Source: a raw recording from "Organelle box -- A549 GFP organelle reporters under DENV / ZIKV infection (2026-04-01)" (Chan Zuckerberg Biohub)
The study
Live human lung adenocarcinoma A549 cells, each well carrying one GFP-tagged organelle marker (SEC61B, TOMM20, EEA1 or CLTA), were imaged in 3D every 6 h on a spinning-disk confocal, in uninfected, Dengue-infected and Zika-infected wells.

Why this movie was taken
It is one field of a collection made to record organelles over time with and without infection; it was not chosen for what it shows. With this marker there are 18 Dengue fields (wells D3, D4), 17 Zika (D5, D6) and 17 uninfected (D1, D2). This is well D4, Dengue. Left: GFP-CLTA, marking clathrin-coated vesicles, as a maximum projection that may not span the cells' full depth (gamma 0.7; brightest parts can saturate). Right: one plane of label-free phase, reconstructed from brightfield. There are 4 frames, at 0, 6, 12 and 18 h after the first; filming began a few hours after virus was added, exact time and dose not given. 0.352 µm per pixel, each panel about 210 µm wide. No channel reports which cells are infected. Cells can move, divide or detach unseen between frames. Bleaching, drift and focus are uncorrected; fields of one well may overlap.

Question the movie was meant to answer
Do the distribution and brightness of the clathrin marker, and the shape and number of cells, change over 18 h in a Dengue-infected well, and if so how?

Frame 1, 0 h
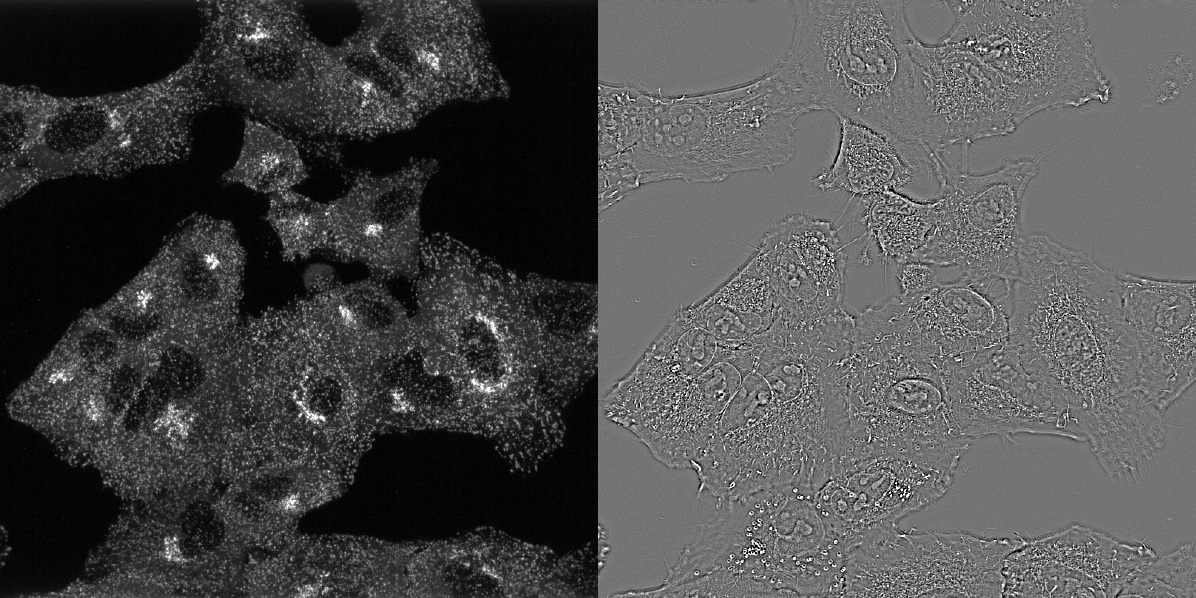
These A549 epithelial cells are trafficking membrane through clathrin, whose three-legged triskelions of heavy and light chains assemble into coats that bud cargo from the plasma membrane and from the trans-Golgi network (TGN) and endosomes, then disassemble into a cytosolic pool. GFP-CLTA, a light chain, reports all three states here: scattered puncta reaching the thin cell margins, probably coated pits and vesicles; a dense cluster beside most nuclei, probably TGN and nearby endosomes; and a diffuse cytosolic haze, with nuclei dark.

In other work, dengue virus can enter by clathrin-mediated endocytosis (PMC2592694), though not in every cell line (PMC4607419), replicates on ER membranes and leaves through the Golgi. Filming began hours after virus was added, so the first entry wave may be largely over; the series mainly probes whether later infection alters this traffic or the cells themselves.

At present the roughly twenty cells look mostly healthy: flat, adherent, in contact as islands with open substrate between them, mostly with clear nuclei and nucleoli. One large cell spreads its juxtanuclear clathrin around about two-thirds of its nucleus, which looks coarse without clear nucleoli; a premitotic Golgi/TGN opening out is possible, as is ordinary variation. A large neighbour carries a shorter arc around somewhat less than half of its nucleus. Two cells near the bottom hold many refractile granules, possibly lipid droplets or vacuoles. A small round body with diffuse signal and few puncta may be a dying cell or fragment. None of this identifies an infected cell.

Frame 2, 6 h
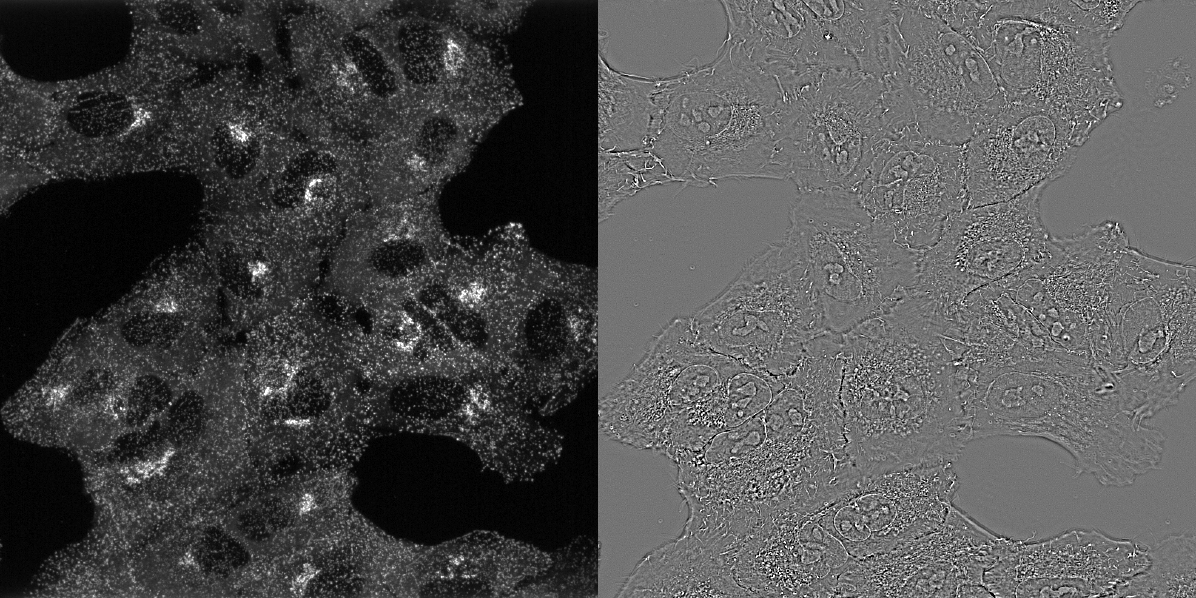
The A549 cells have spread and moved together, joining the upper and central islands into one nearly continuous sheet; bare substrate falls from roughly 36% to 25% of the view. The small, compact cells that stood in the gap at 0 h are no longer recognisable as such; flat cells with broad contacts fill the space. Actin-driven spreading and migration probably did most of this.

One division has probably occurred too. Where the large cell with the widest clathrin wrap and coarse nucleus stood, two nuclei now lie side by side with a straight cell boundary between them, each with its own clathrin cluster on the outer side. This mirror arrangement fits daughters that have rebuilt their Golgi/TGN, although mitosis went unseen and two neighbours pressed together could look similar.

Clathrin traffic keeps its basic layout: puncta still reach the margins, and most nuclei still have a juxtanuclear cluster. In the other large central cell, the arc has become an arc and a separate bar on opposite sides of the nucleus, so this membrane can be rearranged without being lost.

The small round body is gone, probably detached or cleared, and the lower cells' refractile granules are much less evident, though a single phase plane may miss them. No widespread rounding or loss suggests dengue damage; infection remains possible without it.

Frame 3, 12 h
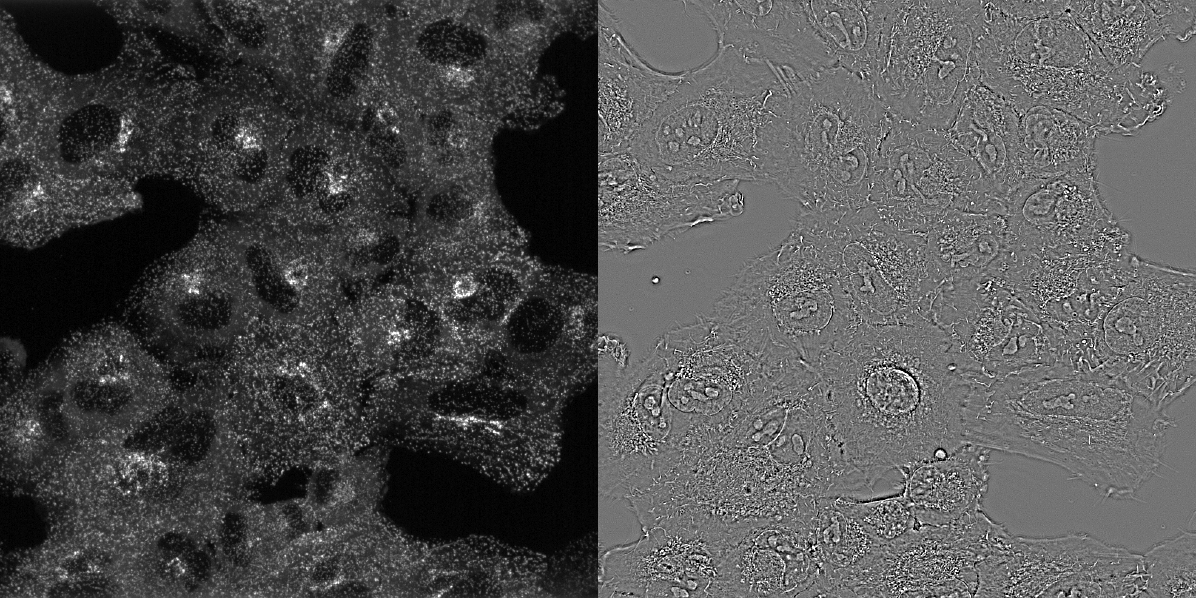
The A549 sheet keeps packing and closing: bare substrate falls to about 17% of the view, and cells take up about a third of the notch on its left side, where a cell from the upper group extends a blunt process. Contacts are also being pulled apart: a small opening among the lower cells borders two small, compact cells with taut edges, where a larger flat cell lay before. They may be recent daughters whose mitotic rounding tugged on their neighbours. Small cells at the upper right could likewise be daughters or migrants.

The clearest change is in one large central cell. Its nucleus is now round and sharply outlined, with coarse contents, while the arc and bar of clathrin beside it have loosened into patches and puncta around it. This fits prophase, when chromatin condenses and the Golgi ribbon and TGN break up (Golgi unlinking in G2 and fragmentation in mitosis: PMC9263219), but the cell is still flat, so nuclear stress or infection remains possible.

Elsewhere juxtanuclear clathrin persists as clusters, small rings or, in a lower-right cell, a long band. Several clusters look looser, but surface puncta remain abundant. A rounded body with diffuse GFP-CLTA has appeared at the left edge, perhaps a dying cell, but there is no collapse or widespread rounding attributable to dengue.

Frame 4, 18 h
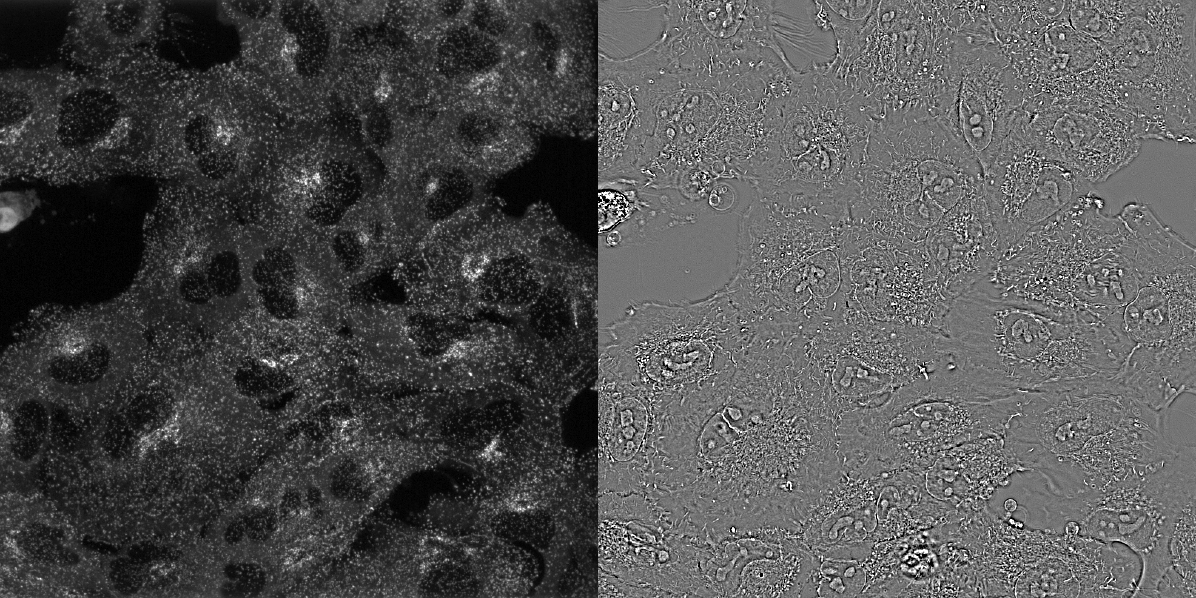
The A549 sheet is still closing, with bare substrate down to about 9% of the view: cells have filled the inner part of the left notch, over half of the right-hand opening and most of the lower-right one. The left notch shrinks little overall, because the blunt-ended cell on its upper flank no longer stands there. In its place are a rounded, refractile cell with diffuse GFP-CLTA, probably dying, and a trail of fragments. The blunt cell may have rounded up and begun to die, or withdrawn while another died. A small gap among the upper-left cells is crossed by fine parallel strands, probably retraction fibres, showing that cells there have pulled back.

The large central cell's round, coarse nucleus is no longer recognisable. Flat cells with ordinary nuclei and nucleoli occupy its place, and a compact clathrin bar lies beside one. This fits completed mitosis and Golgi/TGN reassembly, but the division went unseen and replacement by neighbours is possible.

A vesicle-filled round body lies near the bottom. Such isolated losses can occur without virus.

Elsewhere juxtanuclear clusters and surface puncta persist. Puncta are about 15% dimmer than at 0 h, but uninfected fields dim equally, so bleaching or crowding is likelier than dengue. Uninfected cells also close their gaps this way. Over 18 h, clathrin is repeatedly rearranged without collapse, and nothing here is specifically attributable to dengue.

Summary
Clathrin triskelions cycle between a cytosolic pool and coats that bud vesicles from the plasma membrane, TGN and endosomes. GFP-CLTA shows this organization throughout as haze, scattered puncta and juxtanuclear clusters. At 0 h, about twenty flat A549 cells form islands with mostly compact clusters; one large cell wraps clathrin around two-thirds of a coarse nucleus, and another carries a shorter arc. By 6 h the islands have joined, and a mirror-image pair of nuclei, probably daughters, lies where the first large cell was. At 12 h the other large cell has a round, coarse nucleus and clathrin loosened into patches, resembling prophase. By 18 h that nucleus is unrecognisable and bare substrate has fallen from about 36% to 9% of the view, while small gaps still open. A probably dying cell and fragments lie where a blunt-ended cell stood in the left notch at 12 h. Surface and juxtanuclear clathrin both persist.

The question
This movie answers partly. Cells spread, merge and increase in number (roughly 24 to 36 visible nuclei), with division probable and immigration possible; only isolated cells look rounded or dying. Three uninfected fields from two wells close their gaps similarly. Puncta contrast falls about 15% here and 14–15% in those fields, so dimming is not specific to the Dengue well. Juxtanuclear clusters also lose contrast against the cytoplasm: by 32–38% in three Dengue fields (two wells), this one included, and 14–26% in the uninfected ones. That may hint at looser clusters with infection, but this field ends close to the uninfected ones, wells are few, and density, focus and starting values differ. Without an infection marker, no change in a given cell can be assigned to dengue.

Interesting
1. Two large cells with coarse nuclei and spread-out clathrin (0 h and 12 h) were each followed 6 h later by flat cells with ordinary nuclei, in the first case a mirror-image pair. Premitotic Golgi/TGN breakup and division are plausible (moderate confidence; Golgi unlinking in G2: PMC9263219); nuclear stress, infection or replacement by neighbours are alternatives. Imaging every 5–10 minutes with a DNA dye, a TGN marker and later viral-antigen staining would separate them.

2. Juxtanuclear clathrin takes different shapes: a wide wrap at 0 h, arcs at 6 h, a long band at 12 h. An uninfected cell also carries a long array along its nuclei, so such shapes do not need virus; cell-cycle stage, spreading and microtubule layout may set them. The band's cell also shows straight, fibre-like lines in phase. TGN46, AP-1, AP-2, tubulin and actin staining would identify the membrane, and micropatterned cells would test the role of shape.

3. The round bodies at 0 and 12 h and the rounded cell at 18 h show mostly diffuse CLTA with few puncta. Dying cells may lose coats into the cytosol (low confidence), but a rounded uninfected cell with retraction fibres, perhaps mitotic, also looks diffuse, so thickness may simply blur puncta. Caspase and membrane-integrity dyes, full-depth stacks and transferrin uptake would test this.

